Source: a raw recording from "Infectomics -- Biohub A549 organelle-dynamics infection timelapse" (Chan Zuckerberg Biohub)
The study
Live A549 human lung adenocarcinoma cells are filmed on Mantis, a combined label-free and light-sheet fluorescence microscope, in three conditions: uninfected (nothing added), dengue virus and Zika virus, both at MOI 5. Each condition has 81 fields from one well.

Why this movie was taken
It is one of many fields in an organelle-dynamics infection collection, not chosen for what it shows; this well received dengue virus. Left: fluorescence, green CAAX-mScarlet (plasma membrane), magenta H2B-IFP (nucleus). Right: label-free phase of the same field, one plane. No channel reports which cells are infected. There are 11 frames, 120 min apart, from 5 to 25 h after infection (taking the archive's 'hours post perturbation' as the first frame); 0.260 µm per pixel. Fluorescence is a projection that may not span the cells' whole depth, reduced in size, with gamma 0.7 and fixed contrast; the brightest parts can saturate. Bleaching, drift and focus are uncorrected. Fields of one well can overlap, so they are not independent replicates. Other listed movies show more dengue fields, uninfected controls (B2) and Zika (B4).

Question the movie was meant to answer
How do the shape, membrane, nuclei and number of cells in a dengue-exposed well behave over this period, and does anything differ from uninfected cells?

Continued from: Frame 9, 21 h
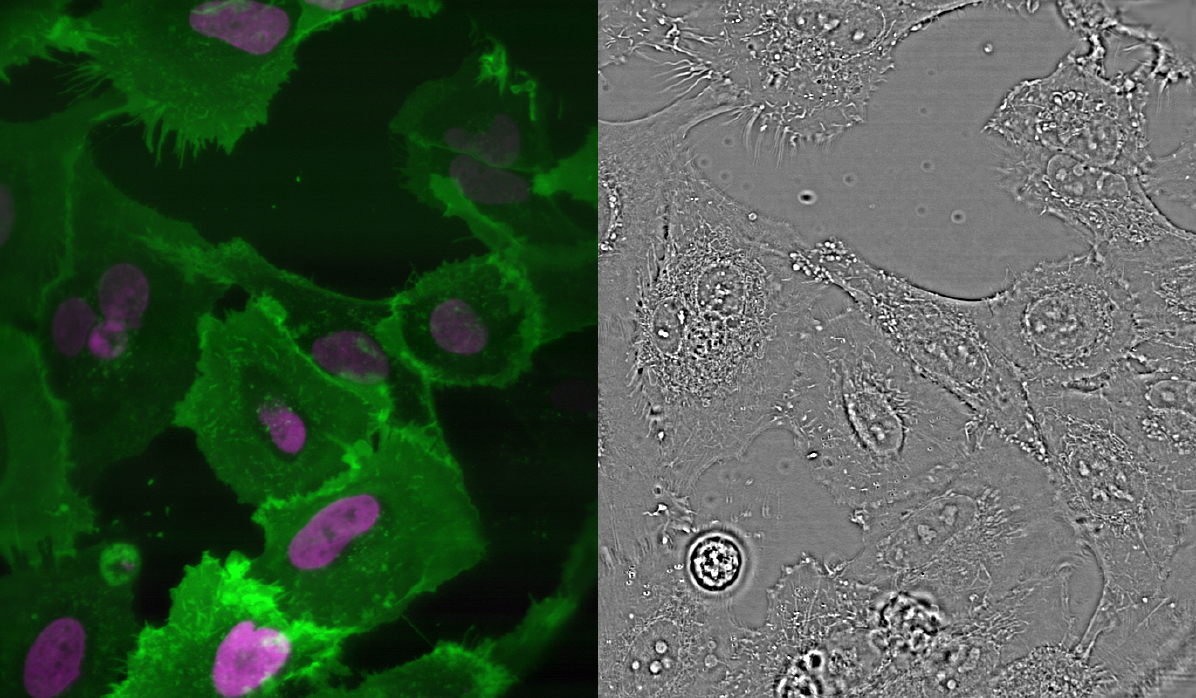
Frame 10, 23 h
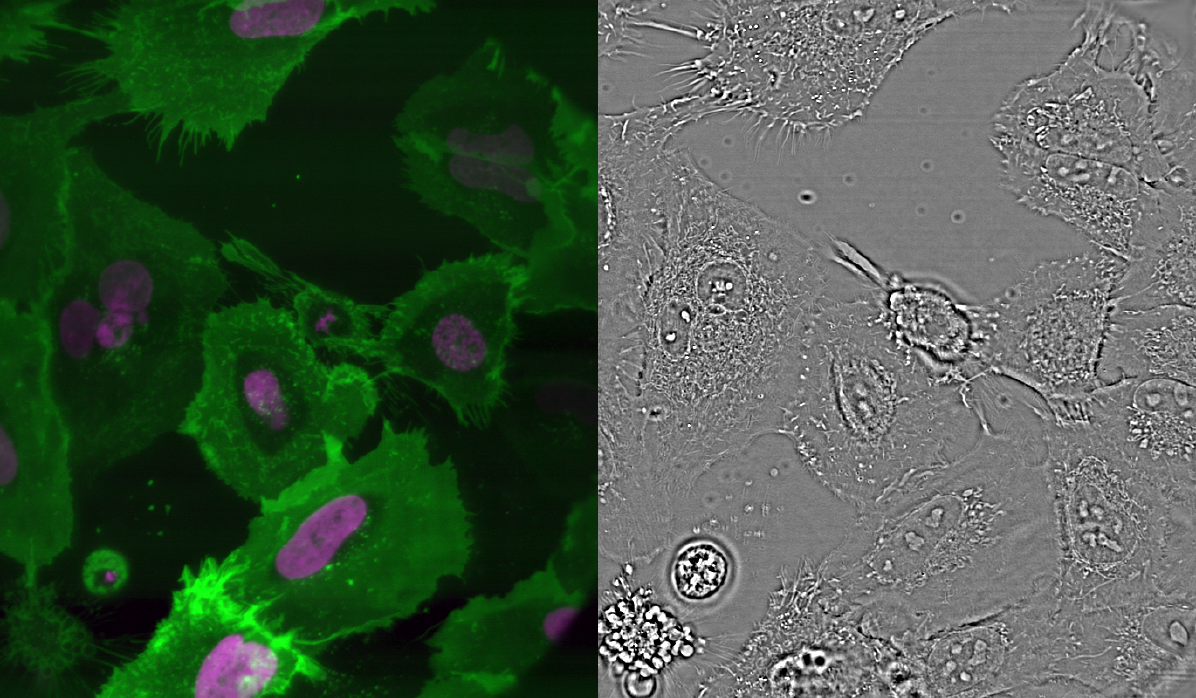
The cell above the central pair has probably entered mitosis. Its spread body has rounded up, its interphase nucleus has given way to a small, irregular H2B-IFP mass, and CAAX-mScarlet-lined retraction fibres still tether it to its former footprint. This suits prometaphase or metaphase; early apoptosis remains possible, though large blebs are absent. The upper central partner pushes a rounded lobe into the vacated space. In the small round-nucleus cell, H2B-IFP has become coarsely mottled and phase no longer shows nucleoli or a nuclear outline, probably prophase condensation.

At lower left, a second cell is dying: the spread cell there, whose nucleus and bright nucleoli looked intact at 21 h, has collapsed into a mass of blebs over radiating retraction fibres, with its nuclear H2B-IFP no longer visible, favouring apoptosis. The mass probably stands above the imaged depth. The earlier corpse's chromatin clump is brighter again, so part of its dimming at 21 h was probably also depth. The upper partner's faded nuclear end has switched sides, supporting tilt.

A labelled cell has spread back in at the lower-right edge, so crawling across the border explains some gains and losses there. Two nearby deaths could fit dengue cytotoxicity, but neither cell is known to be infected, and probable division alongside them argues against uniform arrest.

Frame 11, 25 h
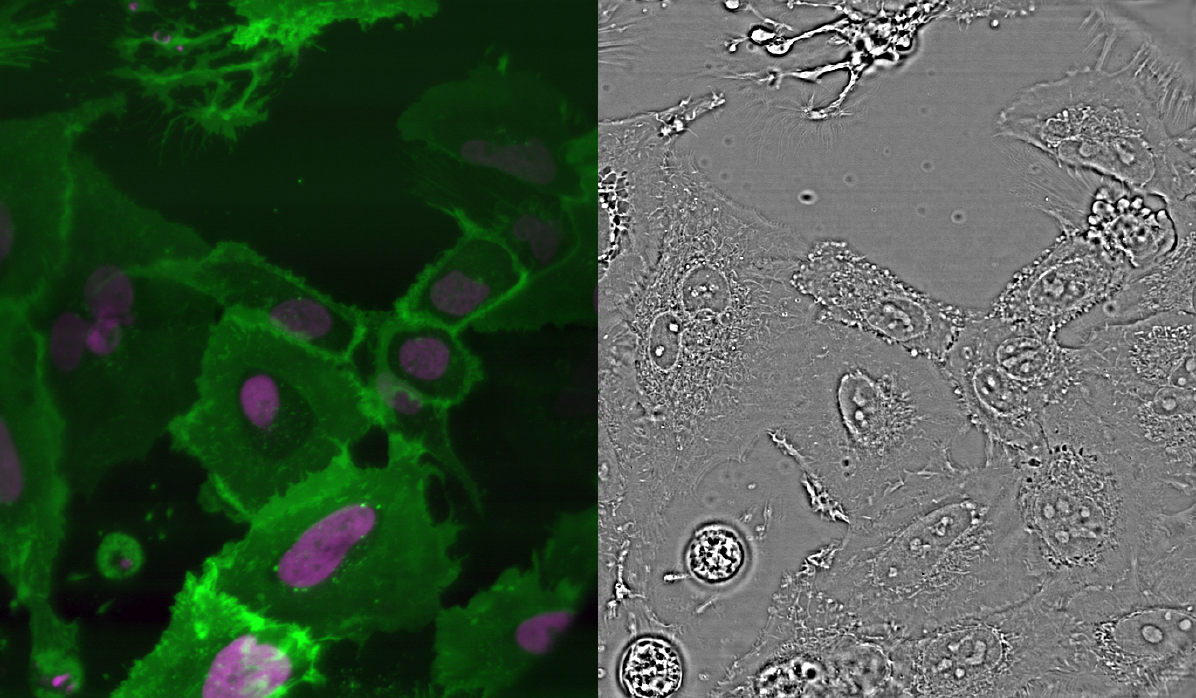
Two divisions have probably finished since 23 h. Where the rounded cell and the small round-nucleus cell stood, four smaller cells or nuclei now sit, with smooth interphase H2B-IFP, nucleoli in phase and CAAX-mScarlet-rich borders. The three measurable nuclei cover 143 to 155 µm², against about 190 and 225 µm² in the two parents at 21 h. This supports mitosis over apoptosis in the first cell and prophase in the second, although exact sister pairs cannot be assigned. One dim nucleus lies under or against its neighbour. The upper central partner has spread against these new cells.

Death has also spread. The top cell has collapsed into refractile, beaded branches, probably retraction fibres left as its body shrank, with only small H2B-IFP fragments visible. The blebbed lower-left cell has become a smooth sphere with a chromatin clump, repeating the first corpse's course. One of the upper-right pair probably now blebs over a shrunken but still-visible nucleus, perhaps early apoptosis, though debris on top is possible. A cell at the left edge has filled with a honeycomb of large vacuoles, perhaps stress or early degeneration.

Late, clustered deaths are compatible with dengue cytotoxicity, but neighbours still divide, crawl and adhere. Without an infection marker, only comparison with uninfected fields can show whether this death is excessive.

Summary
A549 cells hold an epithelial patch together by balancing actin-driven spreading against shifting cell contacts. From 5 to 11 h, separated, spiky cells flattened and joined into a loose network, and two cells, one of them unlabelled, probably divided between 5 and 7 h. Until 17 h, lamellae advanced, ruffled and withdrew, and CAAX-mScarlet showed neighbours overlapping and then re-forming narrow borders, as the central pair did at 13–15 h. From 7 to 17 h, H2B-IFP showed interphase nuclei turning and deforming, with no clear mitosis or death.

After 17 h, cells were both lost and gained. A lower-left cell had rounded and fragmented by 19 h, a second blebbed at 23 h, and the top cell had collapsed to beaded remnants by 25 h. These deaths resemble apoptosis, though no marker confirms it. The faint upper-right cell probably divided by 19 h. Two more cells probably divided between 23 and 25 h, leaving four smaller interphase cells or nuclei. Most remaining cells stayed spread, and some moved in or out of view.

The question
This movie answers the question partly. The dengue-exposed cells spread and kept remodelling contacts (5–17 h), then at least three probably died (19–25 h) while others divided (5–7, 17–19 and 23–25 h). Membrane ruffling and perinuclear CAAX puncta changed locally, without a shared trend, and most nuclei remained intact. Automated counts of labelled nuclei ended about where they began (17 to 16), and cell-free gaps persisted; unlabelled cells and migration across the edge make true number uncertain.

Three uninfected B2 fields differed: labelled nuclei rose from 14–15 to 23–35, gaps closed, dividing pairs were frequent, and no clear fragmenting corpse was seen, though one foamy aggregate persisted. Two more dengue fields rose only from 15 and 20 to 19 and 23, and also contained refractile or foamy bodies. This suggests less net growth and more death in the dengue well. It does not prove that virus caused it: each condition is one well, fields may overlap, no infection marker exists, and one dengue field already held a refractile sphere at 5 h. In other work, A549 cells at the same MOI of dengue-2 looked like mock cells at 28 h (PMC3966871), so stress, phototoxicity or well differences remain possible.

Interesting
1. The left cell with three separate nuclear bodies stayed spread from 5 to 25 h. Two have smooth chromatin and nucleoli; the third is brighter and mottled. This could reflect an earlier faulty division that A549 cells tolerate. Its persistence is clear, its origin a guess. Lamin and centromere staining, plus longer tracking in B2, would test whether such cells arrest, divide or die.

2. The faint upper-right cell's nucleus curved around a granular zone at 11–15 h, then relaxed by 17 h, before its probable division. Organelles or the centrosome could press on the nucleus temporarily; viral membranes are less favoured, since large perinuclear Zika compartments in other cells rise from about 16 h (PMC10754076). I am moderately sure of the shape change, not its cause. Live ER and centrosome labels, followed by dsRNA or NS3 staining, could separate these.

3. The first corpse remained a smooth sphere through 25 h, without visible engulfment by its neighbours. Clearance may be slow, or the corpse may lie above them. Persistence is fairly certain, the mechanism unknown. Annexin V, a caspase reporter, a membrane-impermeant dye and z-stacks would stage death and test engulfment.

